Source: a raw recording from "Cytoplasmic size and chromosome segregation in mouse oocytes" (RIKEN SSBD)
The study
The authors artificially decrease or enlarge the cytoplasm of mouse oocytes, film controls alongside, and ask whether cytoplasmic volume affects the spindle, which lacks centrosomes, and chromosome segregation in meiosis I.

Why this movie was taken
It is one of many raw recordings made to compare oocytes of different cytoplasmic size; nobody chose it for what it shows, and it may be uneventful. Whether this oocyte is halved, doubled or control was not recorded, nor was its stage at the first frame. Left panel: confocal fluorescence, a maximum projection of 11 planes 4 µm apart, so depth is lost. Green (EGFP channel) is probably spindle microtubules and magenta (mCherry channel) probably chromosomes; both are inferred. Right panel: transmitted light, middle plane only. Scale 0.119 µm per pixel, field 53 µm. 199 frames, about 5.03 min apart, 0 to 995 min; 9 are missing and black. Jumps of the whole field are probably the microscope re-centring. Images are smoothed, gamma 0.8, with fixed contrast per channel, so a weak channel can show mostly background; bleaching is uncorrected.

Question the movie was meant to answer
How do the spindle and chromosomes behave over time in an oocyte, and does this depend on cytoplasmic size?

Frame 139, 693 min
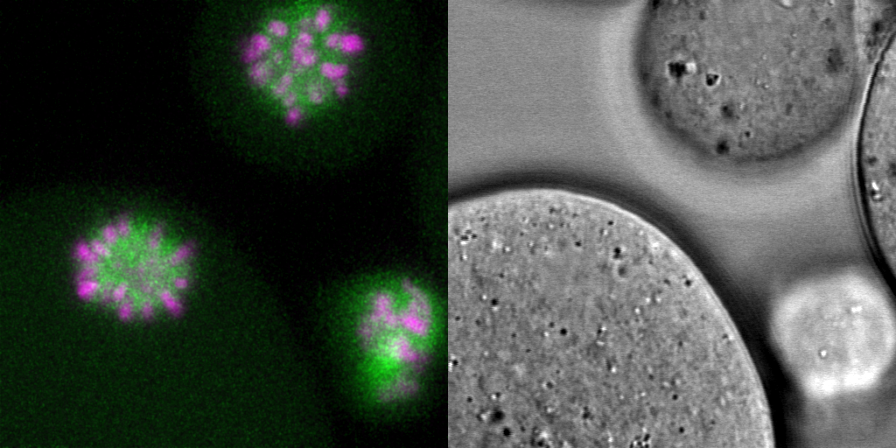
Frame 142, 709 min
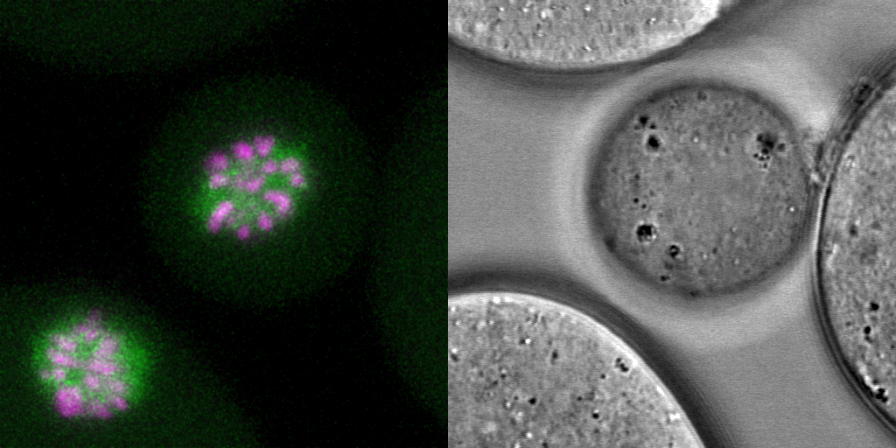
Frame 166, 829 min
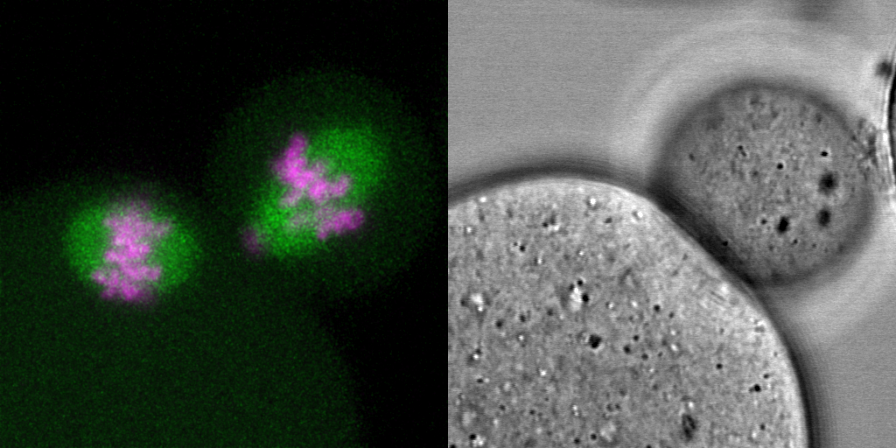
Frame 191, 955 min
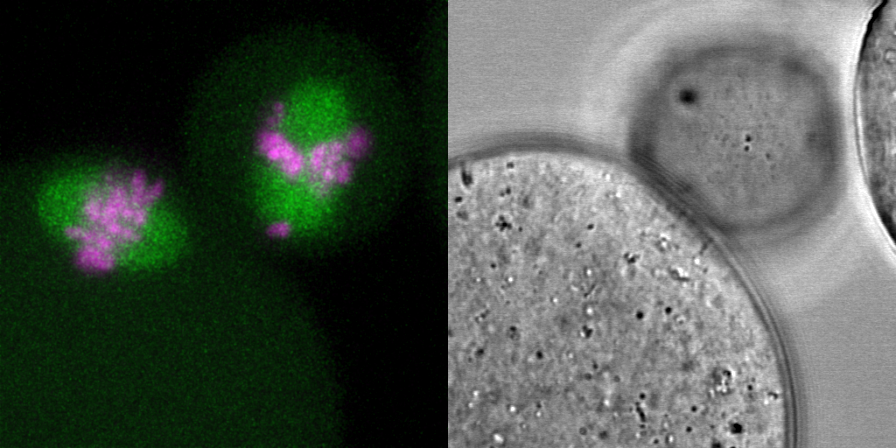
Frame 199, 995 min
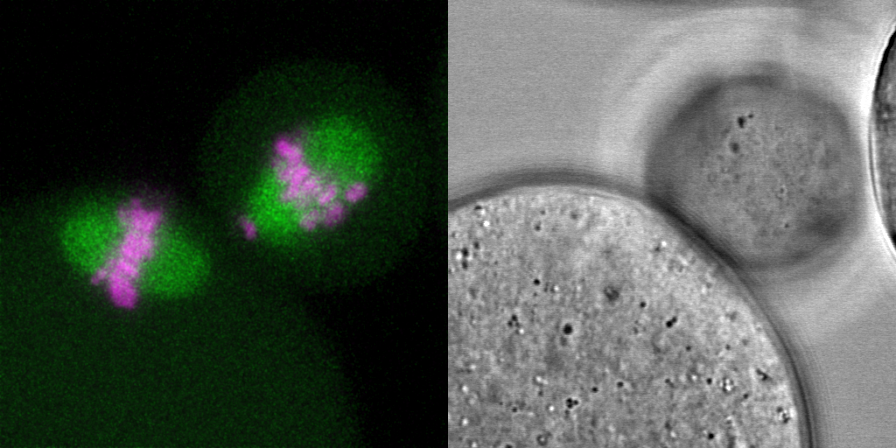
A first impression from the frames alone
Two cells of very different volume carry meiosis II-like spindles of nearly equal length. In side-on views the sphere's spindle is about 19-20 µm long in a cell only about 26 µm wide, while the oocyte's is about 17-19 µm in a far larger, cropped cell. The sphere's spindle therefore spans about three quarters of its cell without being visibly shorter. This bears directly on the study's question: here spindle length does not follow cytoplasmic volume in any simple way. Inference: chromatin or microtubule dynamics may set a preferred length, or a polar body may inherit a disproportionate share of spindle material from the first spindle. It is one pair, measured in projection, and tilt shortens apparent length.

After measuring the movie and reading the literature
A small cell's spindle matches an egg's spindle
In one pair of neighbouring, unrelated cells, a small sphere about 26 micrometres wide, probably a polar body, holds a chromosome-dividing spindle as long (about 17-18 micrometres) as that in a much larger egg, but neither of the two other movies where an egg and its own polar body could be compared later on showed such a match.

The decisive tests, three-dimensional lengths and mature sister pairs of matched age, cannot be made from these projections. The nearest test available, two sister pairs in other movies, came out against equality (0 of 2).

A mouse egg normally keeps nearly all its cytoplasm and discards half the chromosomes in a small polar body. At the end of this movie a small sphere and a large oocyte lie side by side, each with a bipolar spindle. In the last 13 readable frames, where both lie nearly side-on, the lengths are 17.67 and 17.71 µm; a separate line-profile method gives 17.1 and 17.0 µm. Over the whole window the sphere's spindle is about a tenth longer, largely because the oocyte's appears tilted or still assembling. The sphere is 25.8 µm wide and the oocyte about 63 µm, a volume ratio near 14 if both are spherical. So the observation stands, for one pair and in projection.

The two cells are not sisters. This oocyte's own polar body is seen forming beside it and later leaves the field. The sphere is probably the polar body of an earlier oocyte, though two such cells overlap for a few frames and its parent is uncertain. Inheritance of spindle material therefore cannot be judged from this pair.

True sister pairs give mixed evidence. In the two other movies the oocyte spindles are 20.4 and 20.8 µm and the polar body spindles 13.4 and 10.9 µm. Neither is a fair match: one was measured soon after division, and the other polar body is small, squashed and has a stray chromosome mass. Against my reading, two sister pairs in the present movie, shortly after division, have nearly equal lengths or a longer polar body spindle: 13.1 and 13.5 µm for oocyte 3, and 11.5-15.2 against 13.3-16.7 µm for oocyte 1. In one of the other movies too, the polar body's green structure began longer. These structures are immature or left over from the first division, so they do not settle mature length.

I think a chance match, of a short oocyte spindle with a large polar body spindle, is somewhat more likely than a real insensitivity to volume. What is seen is that a 26 µm cell can build a spindle of 17-18 µm; why is untested. Weak dependence on volume in large mouse cells is already known from fused blastomeres (PMC4757572), and larger pig oocytes have smaller spindles than mouse ones (PMC4728387). The source paper could not be read beyond its abstract.

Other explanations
(1) Weak dependence of meiosis II spindle length on volume above some cell size, through chromatin or microtubule dynamics (about 35%). For: equal length and width across a roughly tenfold volume range; near-equality in the two immature sister pairs of this movie; an upper limit to spindle size in large cells is established (introduction of PMC4757572). Against: oocytes elsewhere in the set reach 20-21 µm; the L15 polar body, 21-22 µm wide, had only 13.4 µm. (2) Disproportionate inheritance of midzone material by the polar body (about 10%). For: early polar body structures are at times longer or brighter than the oocyte's; sphere integrated green 37 against 29. Against: the measured sphere is not a sister; depth, expression and projection confound brightness; cytoplasmic green is equal (0.08, 0.09). (3) Tilt hides a longer oocyte spindle (about 10%). For: oocyte length tracks plate thickness and reaches its plateau only at the end. Against: plateau of 17-18 µm in 13 frames with a thin plate; residual tilt of about 20° would hide about 6%. (4) The sphere's wall limits the spindle: not supported in projection, about 4 µm free at each end if centred.

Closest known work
Nearest: PMC4757572 (passages opened). Mouse 2-cell blastomeres: doubling volume raised spindle length from 32.4 to 35.3 µm (not significant), tripling from 34.7 to 40.7 µm (significant). Same: length depends weakly on volume in large mouse cells. Differs: mitosis, manipulated embryos, and it argues the upper limit is not reached and the nuclear/cytoplasmic balance matters. PMC4728387 (passages opened): mouse-pig nuclear transfer; cytoplasm sets meiotic spindle size, and larger pig oocytes have smaller spindles (MII 13.3 against 30.5 µm in mouse); no polar bodies measured in the passages read. PMC12800424 (passages opened): no matching comparison in those passages. PMC7341875 (abstract only): Nampt loss lengthens oocyte spindles. PMC3179692 (opened, search terms not found). Left as new: only a single polar-body-like cell and oocyte pair of equal length.

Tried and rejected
Could the data processing have made it? The maximum projection shortens tilted spindles and could produce a false match in either direction; 4 µm plane spacing adds uncertainty in depth. Smoothing and gamma cannot make two spindles equal by themselves, and three thresholds and a profile method agree. Only the last 13 readable frames give exact equality; choosing them favours the claim. Circle fits of the cropped oocyte first failed, then gave 53-68 µm from three frames and failed for oocyte 1; refitted over 33 frames. Polar body areas in L5, and L15 frame 142, failed by merging with the oocyte and are not used. A contour script failed. Chromosomes were not counted. Frame 122 of this movie is unusable because spindles overlap. Ten searches found no open paper comparing polar body and oocyte spindle lengths.

